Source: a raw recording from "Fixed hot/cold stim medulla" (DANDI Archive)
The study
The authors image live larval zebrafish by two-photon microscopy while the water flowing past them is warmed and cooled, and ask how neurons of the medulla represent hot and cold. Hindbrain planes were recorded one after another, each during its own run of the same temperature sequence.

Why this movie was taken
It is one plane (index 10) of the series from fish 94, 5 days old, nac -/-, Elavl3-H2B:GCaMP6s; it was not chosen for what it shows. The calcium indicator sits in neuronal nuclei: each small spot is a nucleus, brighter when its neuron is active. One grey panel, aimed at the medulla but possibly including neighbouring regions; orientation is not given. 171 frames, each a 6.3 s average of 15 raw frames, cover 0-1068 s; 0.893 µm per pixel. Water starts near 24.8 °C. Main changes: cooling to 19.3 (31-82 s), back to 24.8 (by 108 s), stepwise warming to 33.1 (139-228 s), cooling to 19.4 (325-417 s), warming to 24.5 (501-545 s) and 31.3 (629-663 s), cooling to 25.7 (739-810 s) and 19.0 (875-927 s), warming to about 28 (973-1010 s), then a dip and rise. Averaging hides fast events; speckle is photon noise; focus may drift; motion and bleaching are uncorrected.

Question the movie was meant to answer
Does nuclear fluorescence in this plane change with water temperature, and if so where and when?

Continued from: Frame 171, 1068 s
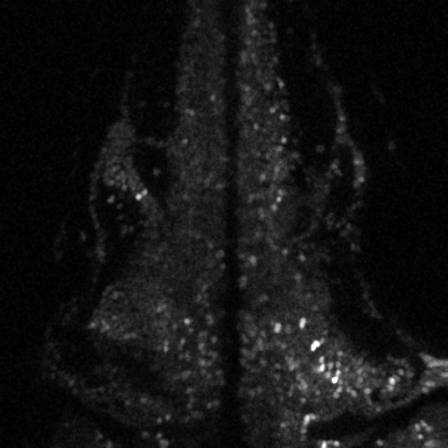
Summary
In other work, thermal signals from sensory ganglia are transformed in the larval hindbrain into swimming and turning commands. Here H2B-GCaMP6s reports slow nuclear calcium. The view through the tissue shifts often and partly recurs with temperature, so many brightness changes are different cells entering the plane.

Neurons of the lateral cluster beside the probable ganglion were recruited in all three coolings to about 19 °C: by roughly 70% from 25 to 75 s, 65% from 371 to 415 s, and 60% from 873 to 917 s, rising further to 936 s. In held cold they faded, by 440-484 s and again from 942 to 967 s, before rewarming. Cooling within the warm range (31.5 to 25.7 °C, 739-810 s; 31 to 25 °C, 325-371 s) did not recruit them. This suits neurons driven by cooling below about 25 °C or by cold onset, followed by adaptation. Two neurons below the cluster behaved differently, staying bright while cold was held and fading on rewarming, in both long cold periods.

The first and last coolings also brightened the opposite cluster and, at least in the last, the narrow end. Neurons of the opposite cluster brightened near peak heat (220-232 s) and at 653-672 s; the second time their average held until cooling began at 739 s, although the brightest members faded sooner. In the final dip and rise several of them weakened and recovered, but with movement.

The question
The movie answers partly. Nuclear fluorescence probably changes with temperature, most convincingly in the ganglion-side lateral cluster during cooling. Views matched for plane (886 with 905 s, 898 with 917 s, 905 with 930 s) show it gaining 25-30% each time, while the ganglion gains 4-14%. Bright nuclei there rise from about 10 to about 30 in each cooling and return to about 10 in long-held cold, which argues against simple tracking of absolute cold in most cells. Two recordings of other planes of this fish brightened on both sides in the same three coolings, so the cold response is not peculiar to this plane. Heat recruitment opposite (653-672 s) is probable but less secure, because similar views recur whenever the water is warm. Cold onset, arousal and motor activity cannot be separated. Movement spoils many comparisons, notably at 25, 113 and 999 s, and whether these clusters belong to the medulla is unknown.

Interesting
1. The two sides are not simple opposites. The ganglion-side cluster responds most to cooling, but the opposite cluster brightens with both heat and two of the three coolings. Mixed hot and cold cells in one cluster could explain this, as could a tilted plane sampling different depths on each side. Low confidence in any lateral difference; volumetric imaging with registration would test it.

2. Neighbouring neurons differ in persistence. Most in the cooled cluster fade in held cold, a pair stays bright, and two neurons below rise with cooling, hold (440-509 and 942-967 s) and fade on rewarming. These could be adapting, temperature-independent and cold-sustained types. Fairly high confidence that the two below repeat their behaviour, moderate for the types; cold steps of varied length and speed, with cells tracked, would test this.

3. The fish flickers between two planes from about 804 to 942 s. Excursions at 823 and 861 s, in nearly steady water, show that cooling is not needed to produce them, while the slower recurrence of views with temperature suggests thermal movement of tissue or mounting. High confidence in the movement, low in its cause. Tail recording, paralysis and a calcium-insensitive nuclear marker would separate sensory, motor and focus effects.

